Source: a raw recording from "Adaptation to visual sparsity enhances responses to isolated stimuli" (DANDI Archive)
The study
The authors use two-photon calcium imaging in the optic lobe of living, head-fixed Drosophila shown light and dark patterns, and ask whether and how motion-vision neurons adapt to stimulus sparsity, that is, whether contrast changes are rare and isolated or dense.

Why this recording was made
It is one of many, from different flies and cell types (others include Tm2 and T4/T5). Here L1 lamina neurons, an input to the ON (brightening) pathway, express GCaMP6f (brighter = more calcium; genotype listed as +;UASGC6f_L1(5a);+). Female, 2-7 days old; one optical plane, 930 nm excitation. Top panel: fluorescence. Bottom panel: difference from each pixel's median in this clip (grey none, white brighter, black dimmer). The clip is the first minute (0 to 59.69 s, 195 frames) of a 15 min recording; each frame averages 4 raw frames at a stated 13 frames/s (the file also gives a conflicting 3), so brief events are blurred. Background was subtracted, the images smoothed and enlarged 2x; the clip makers did not correct motion or bleaching. Paired black and white edges may be tissue motion, speckle is photon noise, and faint stripes are stray stimulus light. Stimulus identity and times, scale and orientation are not recorded. The clip was not chosen for its content and may be uneventful.

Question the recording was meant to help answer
How does calcium in L1 neurons change while the fly views light and dark patterns, and does this depend on stimulus sparsity?

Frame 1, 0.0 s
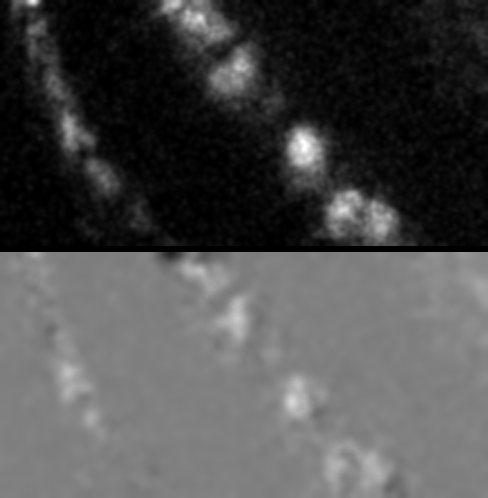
These are L1 lamina neurons, one per visual column, each carrying light signals from the photoreceptors of one point in space into the medulla. From other work, photoreceptors release histamine when light increases, which opens chloride channels and hyperpolarizes L1. Darkening relieves that inhibition, so L1 depolarizes in a graded way and calcium enters its terminals. L1 releases glutamate, which inhibits ON-pathway cells such as Mi1 and Tm3, so the fall in L1 output during brightening helps excite them, together with GABAergic inhibition (PMC6845231). The experiment asks whether L1's calcium response depends on how rare or dense contrast changes are.

GCaMP6f lights two separate rows of L1 processes: a chain of plump, well-separated swellings and a thinner, dimmer, more continuous strand. L1 arborizes in medulla layers M1 and M5, so the rows are probably those two layers, although the frame cannot say which is which. Each swelling is probably one column's terminal, or a few neighbours'.

The L1 signal is about 15% above the clip's median in the thin strand and the isolated terminal midway along the chain, and less in the large cluster. Relative darkness could sustain that calcium: photon noise in the unlabelled tissue between the rows is about three-quarters of its usual level, so little stray stimulus light is arriving. Unbleached indicator at the start would also raise the signal, and dark edges beside some terminals suggest a slight tissue shift.

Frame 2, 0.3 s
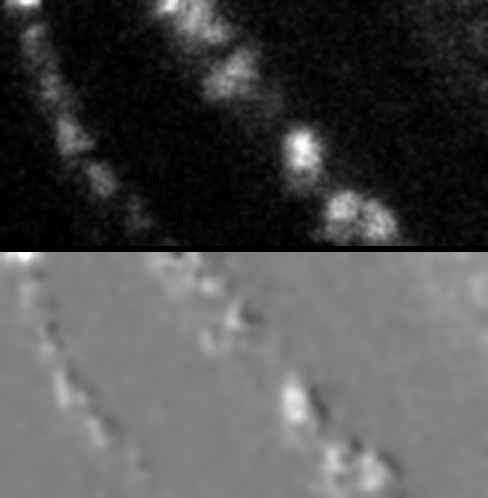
The L1 terminals show no clear calcium event over this third of a second; mostly, the medulla carrying them has moved. Both rows now have a bright margin on the same flank and a dark one opposite, and the swellings keep their order and spacing. Real calcium entry would brighten a terminal across its width rather than gain on one side what it loses on the other. Such small brain movements are common in head-fixed flies, probably driven here by muscle contraction or gut and haemolymph pumping.

The end of the thinner strand brightens sharply where it leaves the imaged field, but this is probably a bright varicosity sliding into view. The isolated swelling and the pair beyond it still sit above their medians over much of their width, so somewhat raised calcium, or less-bleached indicator, remains possible there. A light-driven L1 response should persist once the tissue returns to its usual position.

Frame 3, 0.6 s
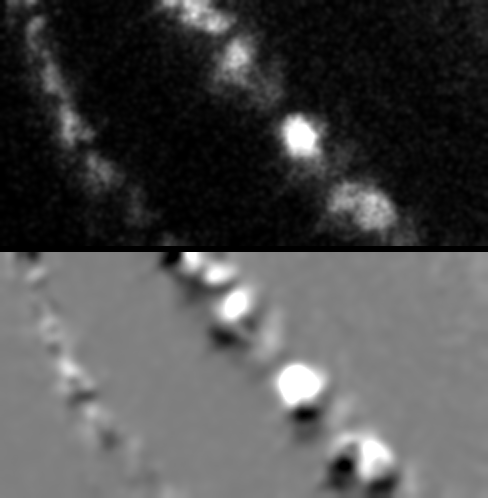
The medulla moves again, further and in a new direction, carrying both rows of L1 terminals along together. The shift probably includes depth: the pair beyond the isolated swelling changes outline, one member losing its distinct shape, and faint processes appear in gaps that were nearly dark. Calcium entry could not rearrange the anatomy like this, but a slightly different slice through the terminals would.

The isolated terminal is the best candidate for a real calcium rise, since it brightens across nearly its whole width and gains more than the dark rim beneath it loses. That weakens my earlier test, because depth movement can also brighten a whole terminal by centring it in the plane. The thin strand brightens little, so nothing suggests a shared, field-wide response to darkening, although one column could respond alone to a local dark pattern. The bright varicosity at the strand's end has left view, supporting the idea that it had merely slid in.

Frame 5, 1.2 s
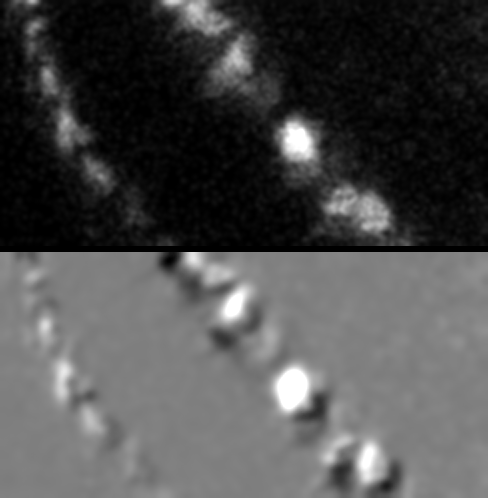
The medulla partly settles back over this half second, and the L1 terminals still show no clear calcium event of their own. The pair beyond the isolated swelling separates into two distinct terminals again, and the faint process that had appeared just before it fades, so the imaged slice has probably returned toward its earlier depth. The tissue also drifts sideways toward the thinner strand, as the isolated terminal's dark rim swings from beneath it to its far side.

The plump terminals lose some of their excess brightness together, while parts of the thin strand gain a bright margin with dark patches opposite. If the rows are two layers of the same L1 axons, a drop in calcium might be expected in both, so this divergence favours movement, although the layers need not respond identically.

The isolated terminal stays well above its median despite the shift, which slightly strengthens the case for raised calcium there, but less-bleached indicator or a favourable depth could still explain it.

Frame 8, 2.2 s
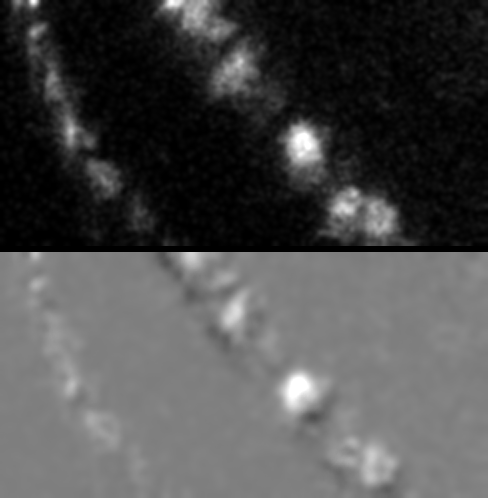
The medulla settles close to its usual position, mostly after about 1.5 s, and the L1 terminals still show no discrete calcium event. Both rows drift back away from the thin strand's side, and the paired bright and dark margins fade together, so much of the earlier excess came from displacement. The isolated terminal loses some of its gain as its dark rim shrinks, which weakens the 1.2 s note's case for raised calcium there.

What remains is a more uniform excess. The thin strand has stayed 12–23% above its median throughout, although the tissue moved far and came back, so displacement explains that excess poorly. Photon noise in the unlabelled tissue has also stayed low, so the screen is probably still dark, and sustained darkness would keep L1 depolarized and its calcium up. From other work, L1 has a sustained response component that grows as luminance falls (PMC8967382). Fresher indicator at the start predicts a similar pattern, and the plump terminals' remaining excess may also include a small depth offset.

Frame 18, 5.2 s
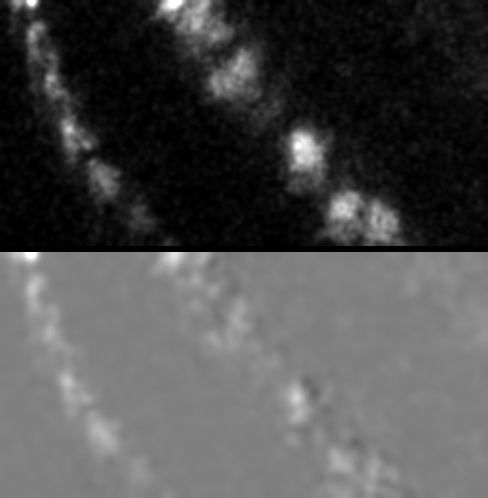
The screen probably brightens and darkens once, and the L1 processes of the thin strand follow with the sign expected of them. Stray stimulus light adds photon noise to the unlabelled tissue between the rows. That noise stays low until 3.7 s, is about 65% higher from 4.3 to 4.9 s, and drops back by 5.2 s. The strand sinks to about 5% above its median while the light is on, at 4.6 s, then jumps from 10% to 38% above it within a third of a second as the light goes off. Light-evoked histamine would hyperpolarize L1 and lower its calcium, and its withdrawal would let calcium flow back in.

The rise spans the visible columns at once and has little paired dark edge, as a full-field darkening would produce, so movement explains it poorly. Bleaching cannot produce it at all. The same light change and the same rise occur at this time in two other L1 flies, which makes a visual response much the likeliest reading.

The plump terminals gain only a few per cent at 5.2 s. The isolated terminal instead sinks fairly steadily, from about 25% to 9% above its median, which could be bleaching, a lasting depth change or slowly declining calcium.

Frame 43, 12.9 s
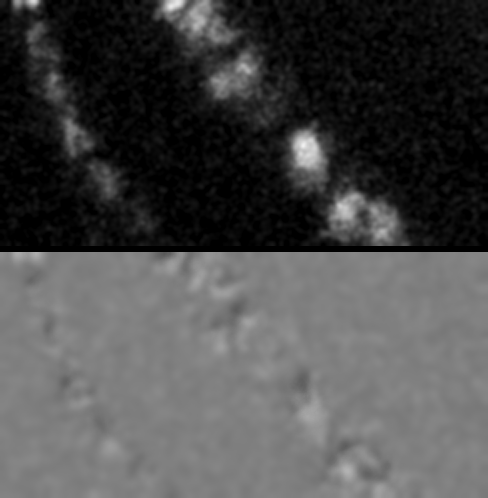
The L1 processes in the thin strand rise and fall together on a regular cycle of about 2 s, almost certainly driven by full-field light and dark. The strand peaks at 5.2, 7.4, 9.5 and 11.4–11.7 s and is low around 6.2–6.8, 8.3–8.9, 11.1 and 12.3–12.9 s. Photon noise in the unlabelled tissue, a sign of stray stimulus light, runs opposite: high near 6.2–7.1, 8.0–8.9, 10.2–11.1 and 12.3–12.9 s and low in between. So L1 calcium is high for each second of darkness and low for each second of light, as histamine inhibition predicts.

The columns switch together along the strand, within about one frame, as a flash filling the field would make them do. The tissue's small sideways shifts do not follow the cycle. Two other L1 flies show the same light cycle and in-phase calcium, whereas a T4/T5 recording shows neither at these times, so a repeated depth shift peculiar to this fly is no longer a good alternative.

The plump terminals follow only weakly. L1 has been found to respond to flashes in both M1 and M5 (PMC6845231), so their weakness here may come from their layer, their position in the focal plane or bright resting fluorescence that does not change.

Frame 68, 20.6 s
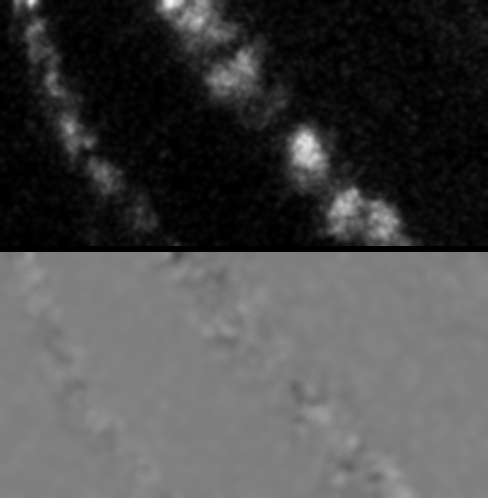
The thin strand of L1 processes gives three more responses to darkening, at 13.5, 15.7 and 17.5 s, and then its calcium declines while darkness continues. The inferred light phases end near 13.2, 15.1 and 17.2 s, and the strand rises within about one frame each time. Over the run of flashes its signal averages about 24% higher in the dark than in the light, while the plump terminals differ by 4% at most and the isolated terminal by nothing measurable. The responses do not clearly shrink with repetition, so rapid adaptation to these flashes is not evident.

After 17.5 s no further flash comes. The strand sinks from about 28% above its median to near it by 20.6 s, along its whole length, although the noise from stray light stays low. From other work, L1 answers a luminance step with a transient followed by a smaller sustained component (PMC8967382), and this slow decline fits that. Bleaching alone would not start at the last flash.

Small medulla shifts continue, but they do not match the strand's cycle in direction or timing, so a recurring tilt is a poor explanation of it.

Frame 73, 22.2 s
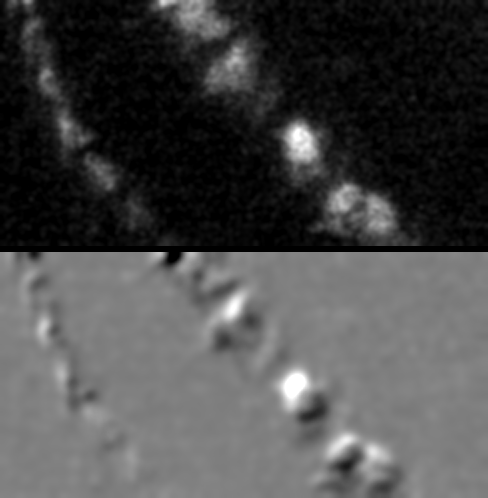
The screen comes on at an intermediate brightness, L1 calcium in the thin strand dips, and then the medulla jerks abruptly. Photon noise from stray light rises between 20.9 and 21.5 s to a level below that of the earlier flashes. The strand falls from about 6% above its median at 21.2 s to 7% below at 21.5 s, then returns close to it, a brief fall expected when light hyperpolarizes L1. Two other L1 flies also dip at this step, so a visual response is likelier than noise.

The large displacement appears within a single frame, about 0.3 s, at 22.2 s, which suits a muscle contraction better than slow drift. It follows the light step by roughly 0.7 s, so a startle is possible, but nothing here shows a cause. It carries both rows together. The isolated terminal's gain exceeds its dark rim, and the pair beyond it takes on a hollower outline, so depth probably changed too. The thin strand shows paired margins without a strand-wide rise. A local calcium rise in the isolated terminal cannot be excluded, but its timing makes movement the simpler cause.

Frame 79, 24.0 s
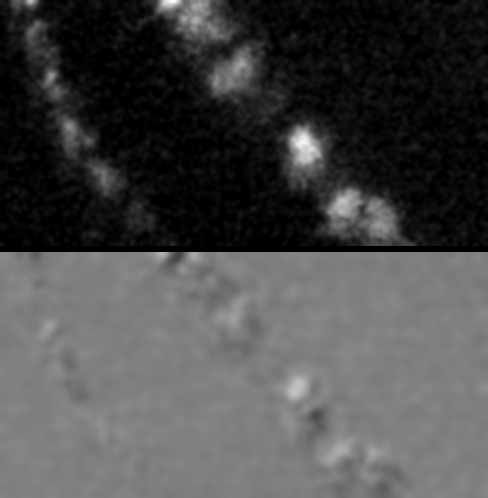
The medulla relaxes back toward its usual position, and the L1 terminals show no separate calcium event as it does. The return is slower than the jerk: part of the displacement is lost within 0.3 s, the rest persists with small reversals until about 23.4 s, and most has gone by 24.0 s. A muscle held contracted and then released could produce this fast onset and slower recovery, though no muscle is visible.

The isolated terminal's excess falls, partly recovers around 23.1 s and fades along with the paired margins on its neighbours, while the pair beyond it regains fuller outlines. This shared time course strengthens the view that its gain at 22.2 s came mainly from position and depth. GCaMP6f could also fade over about a second, so a small calcium contribution remains possible.

The thin strand gains faintly in places at 22.5 s but ends near its median, slightly below in patches, so its earlier strand-wide rise does not recur here.

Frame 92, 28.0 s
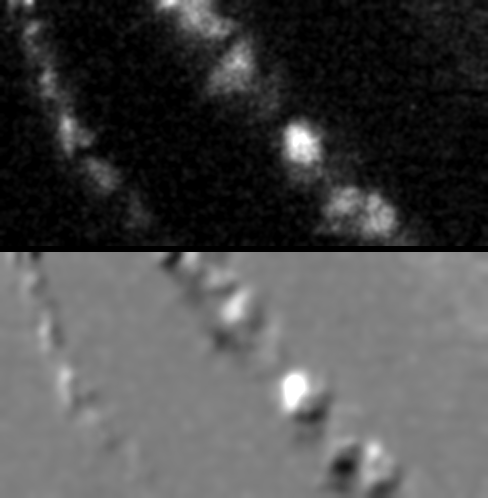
The thin strand of L1 processes gives a brief calcium rise near 27 s while the medulla is again being displaced. From 24.6 to 25.8 s the tissue is nearly still and the strand stays a few per cent below its median. It then rises to about 14% above it at 27.1–27.4 s and is back near its median by 27.7 s. The columns nearest the large cluster brighten at 27.1 s and those at the far end only at 27.4 s, so the rise moves along the strand, as a dark edge crossing neighbouring points in visual space could cause. Overall stray light stays steady, so this is not a full-field flash. Another L1 fly brightens within a frame of the same time, which supports a visual cause.

The displacement appears between 25.8 and 26.8 s and grows through 28.0 s without reversing when the strand fades, so it does not explain the brief rise well. Gut movement, haemolymph pumping or slow muscle tension could drive it. The isolated terminal first brightens across most of its width, then gains a deepening dark rim, while one member of the pair beyond it darkens at its centre and the other brightens. Different calcium in neighbouring columns could do this, but its growth alongside the shared shift favours a changing depth.

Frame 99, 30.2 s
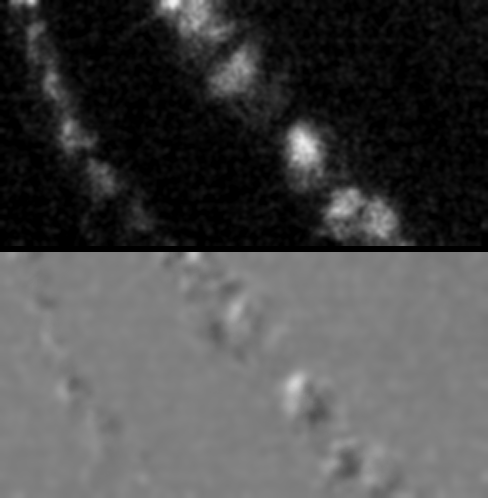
The medulla stays displaced for about another 1.5 s, then springs most of the way back, and the L1 terminals show no clearly separate calcium event. The isolated terminal holds its large gain and dark rim through 29.5 s, with small fluctuations, then loses most of both by 29.8 s. Over the same step, the darkened member of the pair beyond it recovers part of its signal and its partner loses its excess. Opposite changes reversing together fit a return in position and depth, supporting the 28.0 s reading over different calcium in neighbouring columns. GCaMP6f can fade quickly too, so the speed alone would not settle this.

The slow build-up, hold and quick release reverse the 22.2 s episode's fast onset and slower recovery. Sustained tension suddenly released, perhaps from muscle or gut, is a plausible cause.

The thin strand gains weakly during the hold, mostly with paired margins, and ends near its median. A diffuse glow in the tissue beyond the plump terminals peaks at 28.3 s and fades within about a second. It comes about a second after the strand's brief rise, and another L1 fly shows a glow in the corresponding place at this time, so it is probably locked to the stimulus, whether as fluorescence of out-of-focus processes or as stray light.

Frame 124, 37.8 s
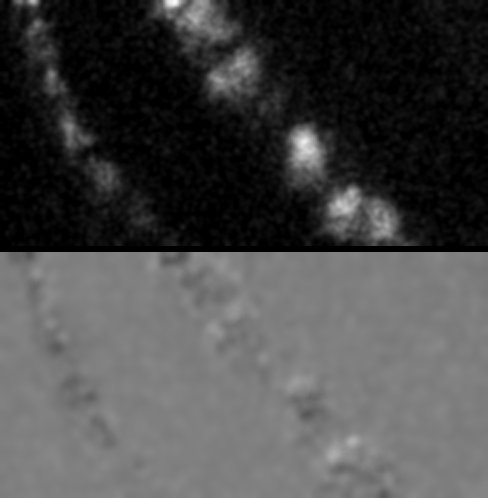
The thin strand of L1 processes loses signal gradually through this interval, from near its median at 31.4 s to about 15% below it by 36.6–37.8 s, possibly as tonic calcium falls. The decline begins soon after the recoil and affects the strand along much of its length, with little matching bright edge. Noise from stray light stays level, so the screen's overall brightness has not changed. Continued adaptation of L1 after its earlier activity, or a locally bright part of the pattern, could lower calcium across these columns, and another L1 fly also declines over much of this time.

Bleaching alone should lower the plump terminals too, but the large cluster and the near member of the pair stay near their medians. A slow tilt that takes the strand out of focus remains possible.

The medulla meanwhile completes its recoil and makes only small, irregular movements. By 32.6 s the isolated terminal has a dark margin on its formerly bright flank, so the tissue has passed its usual position; this offset persists, weakening, to 36.6 s and has changed direction by 37.8 s. The strand stays dim as those margins reverse, so sideways position does not set its brightness.

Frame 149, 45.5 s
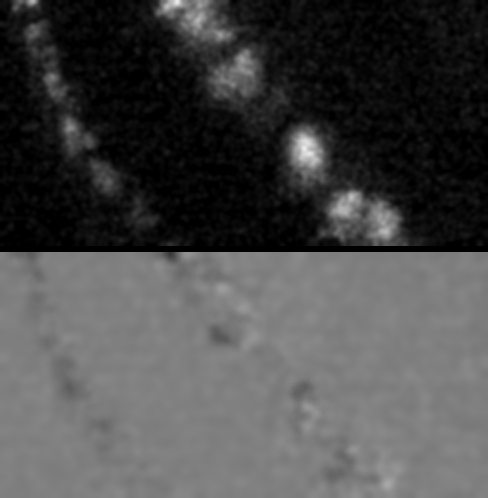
The thin strand of L1 processes dims further, then gives a sharp calcium rise that travels along it, the interval's main event. The strand reaches its lowest point at 39.4 s, about 22% below median. The end farthest from the large cluster recovers first, at 39.7 s, most columns are raised at 40.0 s and the cluster end peaks last, at 40.3 s, about 36% above its own median. The sequence is opposite to that near 27 s, as if a dark feature now crossed these visual columns the other way. The tissue shifts little, and another L1 fly rises at 40.0–40.3 s, so a visual response is likelier than a tilt. Stray light shows no full-field step.

The diffuse glow beyond the terminals rises from 38.8 s, peaks at 39.7 s and fades by about 41 s, so this time it leads the strand. Together with its lag near 28 s, that order places it on the path beyond the strand's far end, perhaps as out-of-focus processes serving more distant columns.

After the rise the strand returns near its median rather than to its low, then sinks again to about 14% below by 45.5 s. The plump terminals show small paired margins but no comparable rise.

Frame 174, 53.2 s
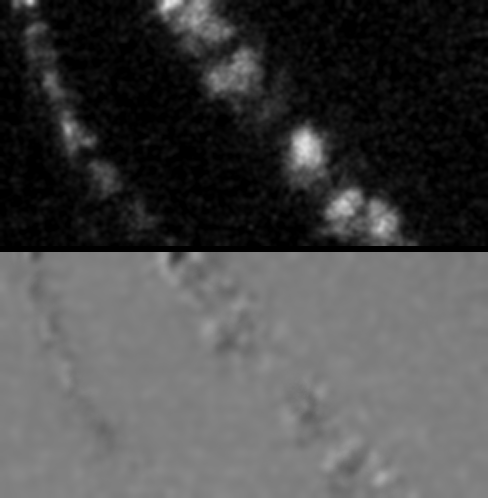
A brief calcium rise again sweeps along the thin strand of L1 processes, ending the low state it entered by 45.5 s. The strand stays about 12–18% below its median until 46.8 s. Its far end recovers at 47.1 s, the middle columns are nearly 30% above their medians at 47.4 s, and the cluster end peaks at 47.7 s as the middle fades. This is the same direction as near 40 s, so a dark feature probably crossed the visual columns in that direction again. Stray light shows no full-field change. The diffuse glow starts before the strand, peaks at 47.4–47.7 s and is gone about a second later, the same order as before.

The strand then holds near its median until about 50.8 s and sinks to 12% below by 53.2 s, another slow decline after a rise. Adaptation or the changing local pattern could cause it, and a depth offset remains possible.

The plump terminals show mostly movement. At 49.2 s the isolated terminal darkens over much of its width with one bright margin; by 50.8 s its dark and bright sides have swapped. This is held through 52.0 s, then mostly gone by 53.2 s. Neighbouring terminals gain mixed margins on the same schedule, so muscle or gut tension probably moved the tissue one way, then the other, with some depth change.

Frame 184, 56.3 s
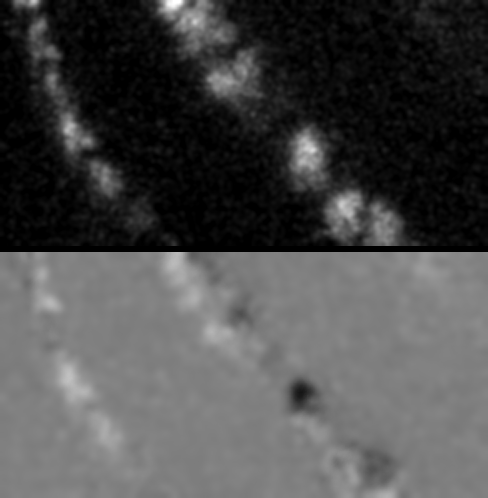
A calcium rise starts at one end of the thin strand of L1 processes and runs along it, after about 2.5 s at 12–18% below median. The cluster end brightens at 56.0 s, while the middle columns are still dim, and at 56.3 s the middle columns reach about 40% above their medians. This is the direction seen near 27 s and opposite to that at 40 and 47 s. A dark feature crossing neighbouring visual columns would relieve histamine inhibition in turn and produce such a sequence, and another L1 fly brightens within about a second of this time. Steady stray light argues against a full-field flash.

The medulla is also moving. The isolated terminal darkens from about 54.8 s, strongly on its cluster-facing side by 55.7 s, and keeps that pattern as the strand switches from dim to bright, so this movement does not time the strand's rise. The large cluster gains mainly on its strand-facing side and the far member of the pair stays dim, so some tilt or depth change may add to the brightness. A faint glow is beginning beyond the terminals, after the strand's near end has responded, as its position beyond the far end would predict.

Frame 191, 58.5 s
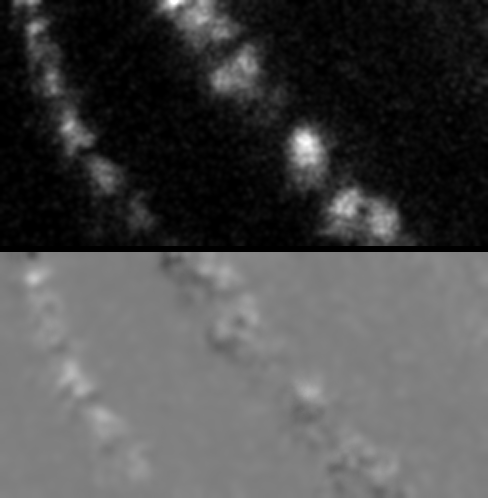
The calcium rise finishes its run along the thin strand of L1 processes, and less than two seconds later the screen goes dark and the whole strand rises together. The far end peaks at 56.6 s as the middle columns drop below their medians, so the rise crosses the strand in about 0.6 s. The middle columns' fall within one frame matches the speed of the strand's earlier falls when light came on, so it is fast enough for GCaMP6f. The diffuse glow follows, peaking at 56.9 s.

Stray-light noise then drops between 57.5 and 58.2 s. The strand jumps from its median to 29% above it at 58.2 s and stays 25% above at 58.5 s, with columns along its length rising together, as full-field darkening should produce. Two other L1 flies show the same light step and rise. The glow keeps fading smoothly through this step rather than switching off, so it is probably fluorescence, not light coming directly from the screen.

The medulla stays displaced until about 57.8 s, then recoils. The isolated terminal remains dark over much of its core through 57.8 s, recovers sharply by 58.2 s and ends with a bright flank opposite a darker one. Its neighbours lose their paired margins on the same schedule, so the return in position is probably the main cause, although it coincides with darkening and a calcium contribution is possible.

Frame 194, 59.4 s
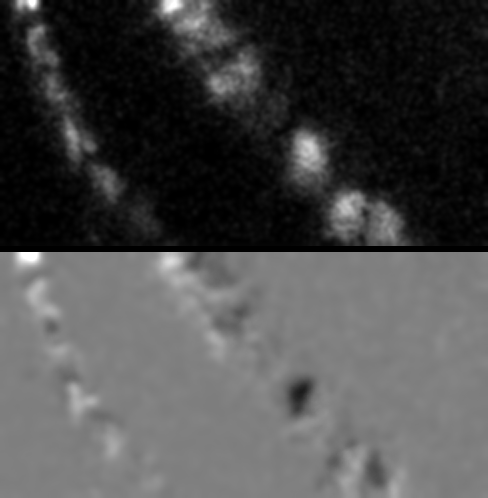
The thin strand of L1 processes holds its raised calcium as darkness continues, easing slowly while the medulla shifts again. The strand goes from about 25% above its median at 58.5 s to 17–18% above from 58.8 to 59.4 s, and noise from stray light stays at its dark level. This decline during steady darkness resembles that after 17.5 s, when L1's transient response to darkening gave way to a smaller sustained one. The strand's gain persists although the isolated terminal's margins change direction, so refocusing is a poor explanation of it. By 59.4 s bright and dark patches alternate along the strand, and a bright varicosity has slid in at its end, so displacement now adds to the signal.

The isolated terminal darkens in its core from 59.1 to 59.4 s, losing more than its faint rim gains. A calcium fall there would be opposite to the strand's darkness response, and its neighbours gain paired margins while the pair beyond it looks more cleanly divided, so a shift with some depth change is likelier.

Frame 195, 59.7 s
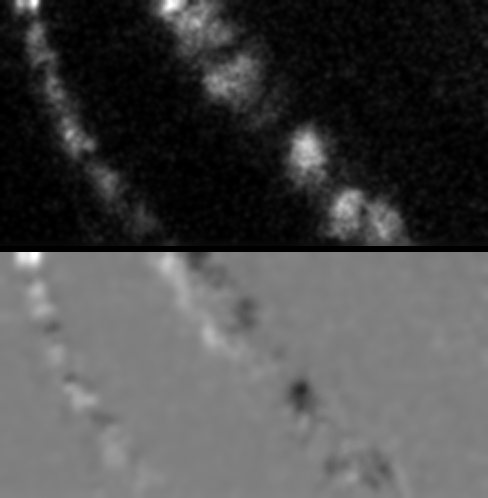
The L1 processes of the thin strand keep a fading response to darkness as the clip ends, and the medulla stays displaced. The strand is still about 10% above its median, less than a third of a second earlier, and noise from stray light remains at its dark level. The strand's gains are patchy and the varicosity at its end remains in view, so movement is mixed into what is probably a declining calcium signal.

The large cluster and the terminal next to it now carry a clearer bright margin on the side facing the thin strand and a dark one opposite, so the tissue has probably slid a little further toward the strand. The pair beyond the isolated terminal loses much of its paired contrast instead. That uneven change suggests some tilt or depth shift as well as sliding.

The isolated terminal's core stays dim but recovers slightly, with little bright rim to balance the loss. A calcium fall in that one column remains possible, but a position slightly out of the plane explains it as well, and darkness should if anything raise L1 calcium.

